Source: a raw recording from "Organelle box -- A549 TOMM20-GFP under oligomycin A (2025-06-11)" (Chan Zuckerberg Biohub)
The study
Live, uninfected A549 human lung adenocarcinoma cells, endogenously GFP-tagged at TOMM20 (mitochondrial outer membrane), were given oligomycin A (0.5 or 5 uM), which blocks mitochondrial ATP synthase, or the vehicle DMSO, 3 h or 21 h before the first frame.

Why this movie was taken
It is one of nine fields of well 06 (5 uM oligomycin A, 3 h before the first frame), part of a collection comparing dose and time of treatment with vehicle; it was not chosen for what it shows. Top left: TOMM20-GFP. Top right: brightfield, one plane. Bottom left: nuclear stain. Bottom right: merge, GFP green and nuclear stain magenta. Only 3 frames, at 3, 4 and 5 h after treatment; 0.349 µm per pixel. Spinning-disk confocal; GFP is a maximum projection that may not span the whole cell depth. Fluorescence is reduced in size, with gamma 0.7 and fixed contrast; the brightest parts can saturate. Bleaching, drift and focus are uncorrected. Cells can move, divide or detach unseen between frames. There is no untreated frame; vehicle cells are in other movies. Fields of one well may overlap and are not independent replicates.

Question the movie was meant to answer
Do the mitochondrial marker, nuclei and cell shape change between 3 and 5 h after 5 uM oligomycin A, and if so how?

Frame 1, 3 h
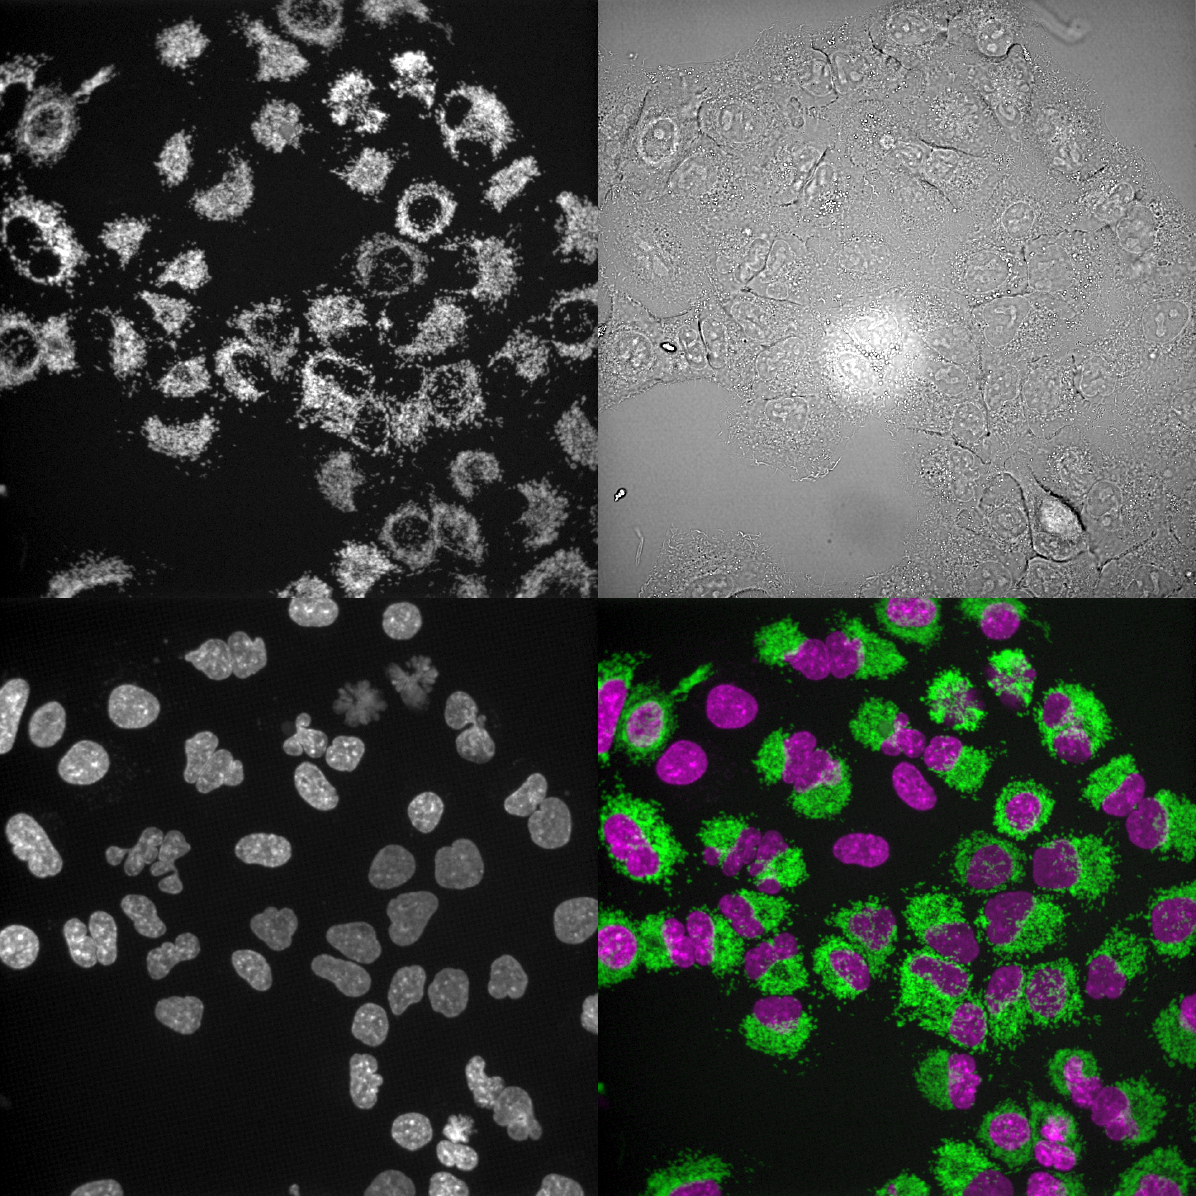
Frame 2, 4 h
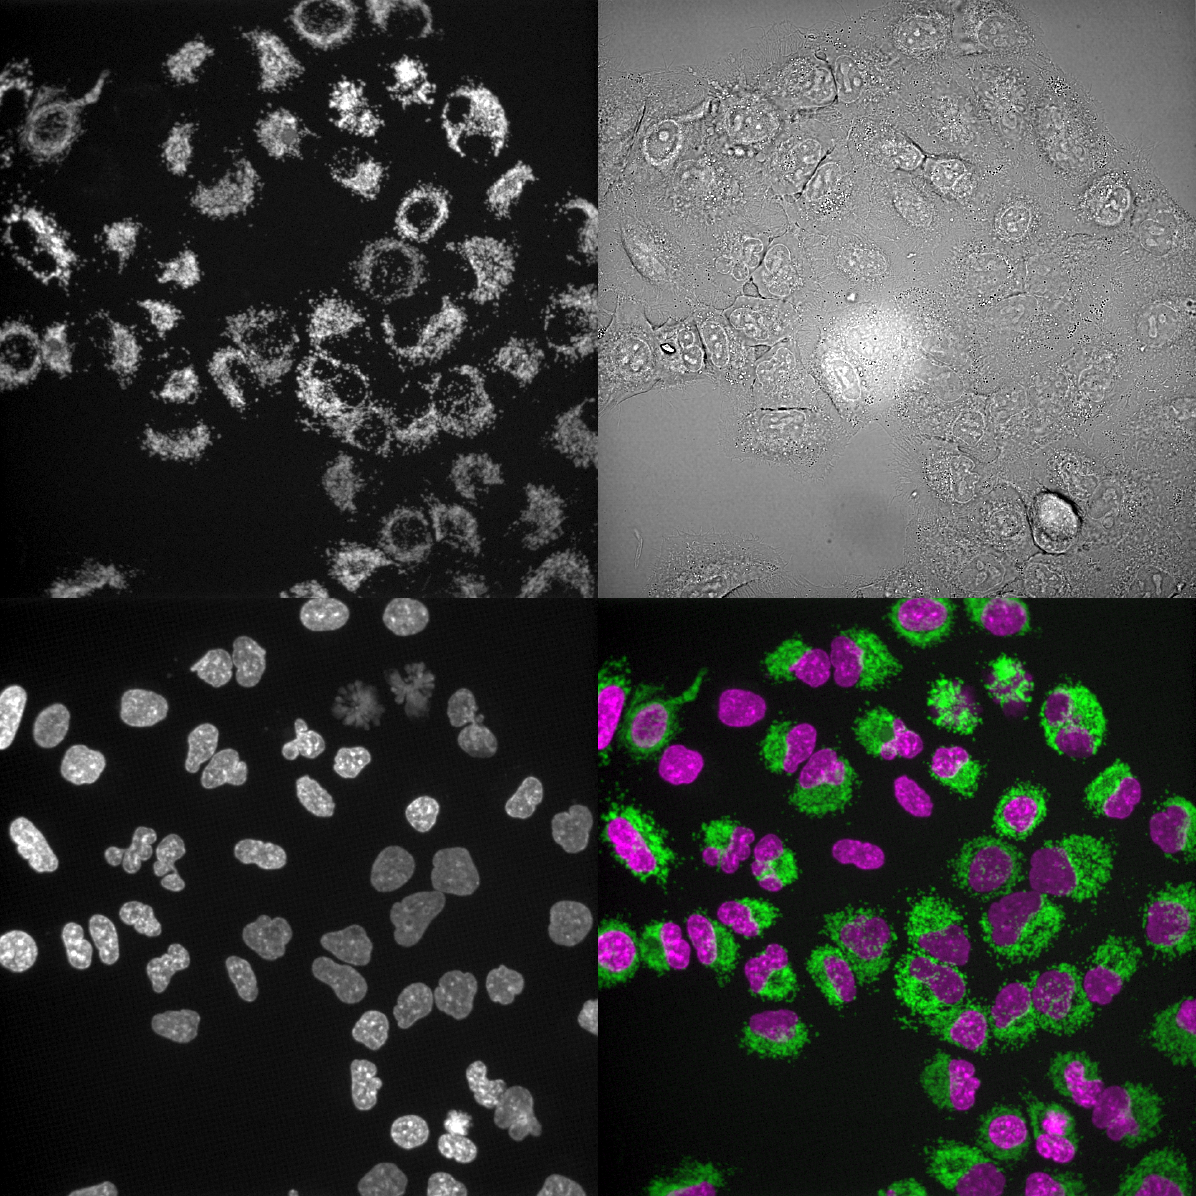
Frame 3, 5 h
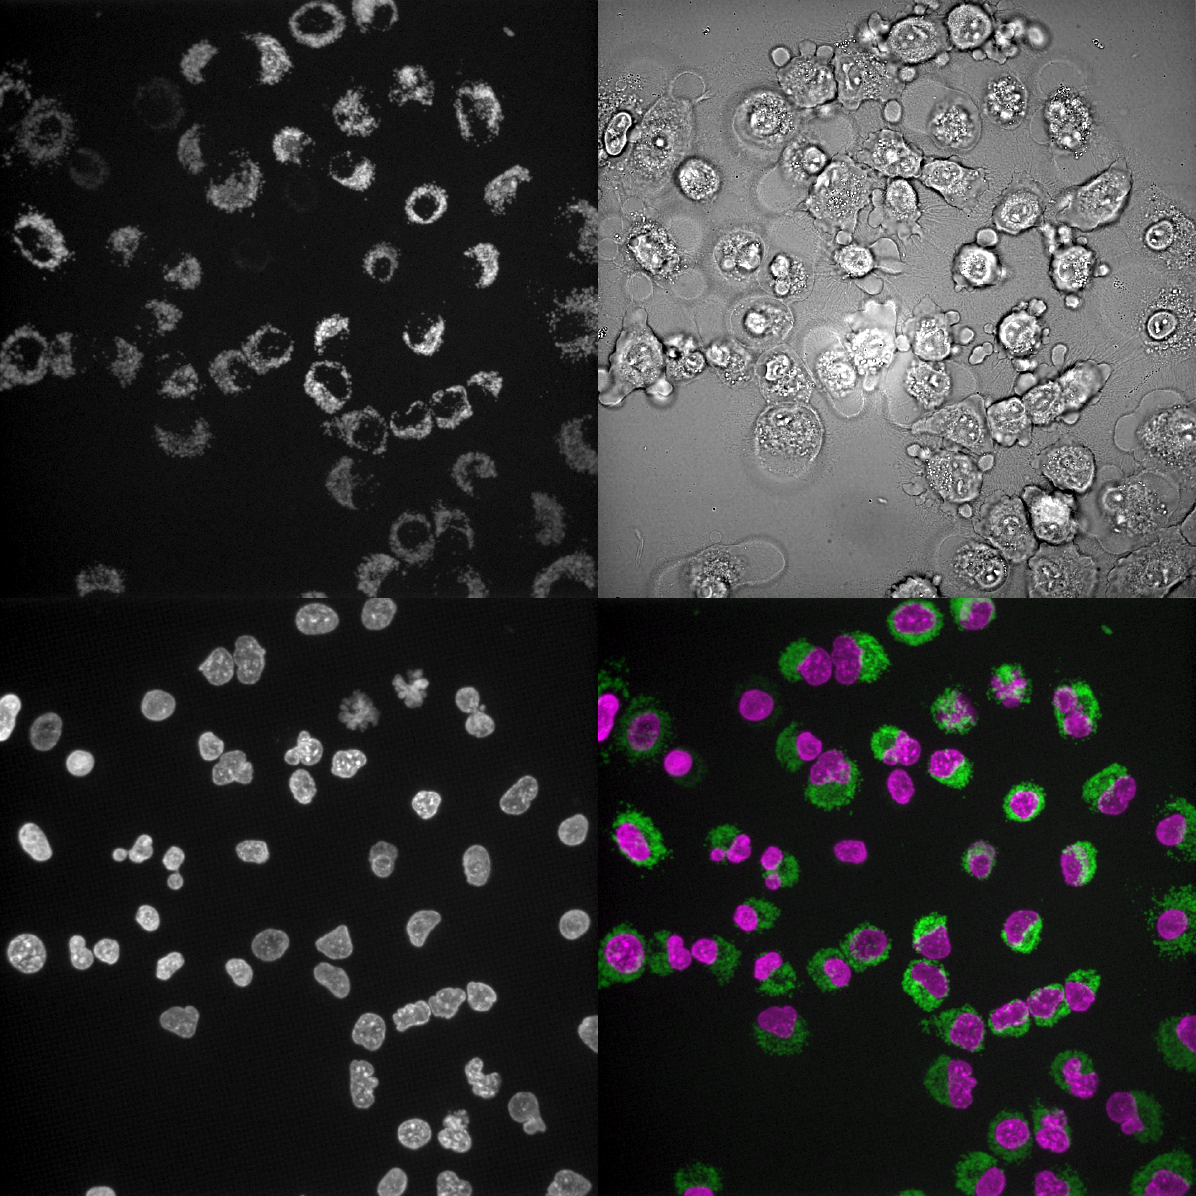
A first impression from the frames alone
Adjacent cells hold dim, prometaphase-like chromatin for 2 h, flat, with mitochondria projected among the chromosome arms. Both cells keep the same rosette in all three frames without dividing and lack mitotic rounding at 3-4 h, although they balloon at 5 h. Their chromatin stain is dimmer than in many interphase nuclei, which is unexpected for condensed DNA, and mitochondria overlap the chromosome region in projection, whereas a spindle normally excludes them. Two neighbours in the same state may be sisters sharing a defect. Possibilities are spindle-checkpoint delay, mitotic failure without cortical rounding because ATP is low, or abnormal chromatin condensation that is not true mitosis.

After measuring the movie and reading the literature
Flower-shaped dim nuclei, probably not stalled cell division
Two neighbouring cells (2 of about 32 nuclei measured) keep flower-like DNA for up to two hours, but it is the dimmest in the field and the cells are flat at 3-4 h, so they look more like deeply lobed ordinary nuclei than cells stuck in division; no marker was available to prove it.

What cannot be tested comes first: there is no lamin, phospho-H3, tubulin or z-stack, so whether these two cells are in mitosis is inferred. The count is 2 cells of about 32 measured nuclei in one field, and none like them in five other fields.

The rosettes themselves are real. They appear in all three frames. From 3 to 4 h the lobes match above a wrong-angle null; from 4 to 5 h the match is weaker and for one cell no better than that null.

The stalled-mitosis reading fits the measurements poorly. After undoing the display gamma the rosettes have the lowest mean and total stain of 33 nuclei at 3 h, with an ordinary nuclear area. A condensed cell in the same field is about four times brighter in mean, and a metaphase plate in another 5 uM field is the brightest object there. In DMSO, a prophase-like cell became compact, then the brightest of its field. Dye uptake varies, so dimness alone is not decisive. But the control mitoses are round in brightfield and the rosette cells at 3-4 h are flat.

Mitochondria over the nuclear centre are the other unusual feature. Central TOMM20 is among the two highest of the field in every frame, apart from rank 31 of 32 for one cell beside rank 32 for the other, which is the same pair. The centre/edge ratio is far above that of control mitoses, yet ordinary interphase nuclei are low as well. So this is atypical for both states, and a maximum projection could create it if mitochondria lie above or below a flat, lobed nucleus. I first took the anticorrelation between mitochondria and chromatin as evidence that mitochondria fill the gaps; ordinary nuclei give similar values, so I withdraw it.

The best account is a finely lobed interphase nucleus. Milder scalloped neighbours exist in the same well, and lobed nuclei exist in DMSO, though none as fine or radial. Against it, no nucleolus is clear inside the rosettes. The shape was present in the first frame, so its cause, any role of oligomycin, and whether the cells are sisters are unknown.

Nearest known work opened: HL-60 interphase nuclei with lobes around the centrosome. Related are deformed nuclei after slippage, lobulated G1 nuclei and mitochondria in nuclear invaginations. What remains new is only this instance in A549. The record reports nothing on it.

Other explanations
1. Flat, stalled true prometaphase, about 15%. For: arms-like outline, persistence, no clear nucleolus. Against: lowest stain, no rounding at 3-4 h, central mitochondria. Dye uptake varies between cells, so dimness alone cannot exclude it.
2. Deformed nucleus after mitotic slippage, about 8%. For: published precedent (PMC13672370). Against: stain is lowest, not doubled (weak, same dye caveat); no division was seen.
3. Abnormal chromatin condensation from energy loss, about 5%. For: ATP depletion compacts chromatin in print. Against: low mean stain; only 2 of about 32 nuclei.
4. Optical product, about 4%. The GFP is a maximum projection, so mitochondria lying above or below a flat lobed nucleus would look as if among its lobes: projection could by itself produce the 'mitochondria among the arms' part. It is less likely to make the radial DNA shape, sharp in repeated frames, although R2's lower lobe is blurred and whether the nuclear stain is projected is not stated. Hourly frames cannot exclude unseen change. Excerpting cannot explain it.
Separate: condensed mitotic-looking cells persisting over all 3 frames were seen in 5 uM (bottom of this field; one metaphase in another), but 1 DMSO cell also stayed condensed 4-5 h while DMSO neighbours rounded. No drug arrest is claimed.

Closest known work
Nearest opened: PMC516025 (passages): in HL-60 cells interphase nuclear lobes often surround the centrosomal region; model of dynein and microtubules pulling the envelope in. Same: interphase lobes round a cytoplasmic centre. Differs: retinoic-acid granulocytic cells, no mitochondria or oligomycin.
PMC13672370 (passages): after mitotic slippage nuclei are deformed by microtubules, reduced by nocodazole. Same: invaginated interphase nuclei. Differs: RPE-1, induced tetraploid cells.
PMC4350100 (passages): YB-1 knockdown gives lobulated G1 nuclei. Differs: HeLa, known cause.
PMC6824578 (passages): genotoxin-induced nuclear invaginations can contain mitochondria. Differs: toxin; deep invaginations.
PMC3694102 (not opened; abstract): ATP depletion hypercondenses chromatin in HeLa; here the rosettes are dim.
Left as new: only this instance, a finely lobed pair in A549 after oligomycin, without a known cause.

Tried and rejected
Fine-scale chromatin/TOMM20 anticorrelation: first looked specific, but ordinary nuclei show the same, so it is withdrawn as evidence. Centre/edge ratio: ordinary interphase nuclei are also low, so it counts against mitosis only weakly. Lobe counts from contours were unstable (R1 9, 8, 5; R2 4, 5, 4). Mirror test for sisters gave r 0.43 against 0.37 unmirrored: no evidence of sisterhood. Segmentations merged some touching nuclei, including the bottom mitotic cell, measured separately in a small circle in a check. Drug-versus-vehicle frequency was not tested: 2 cells, one well, overlapping fields; 0.5 uM and 21 h wells were not opened.

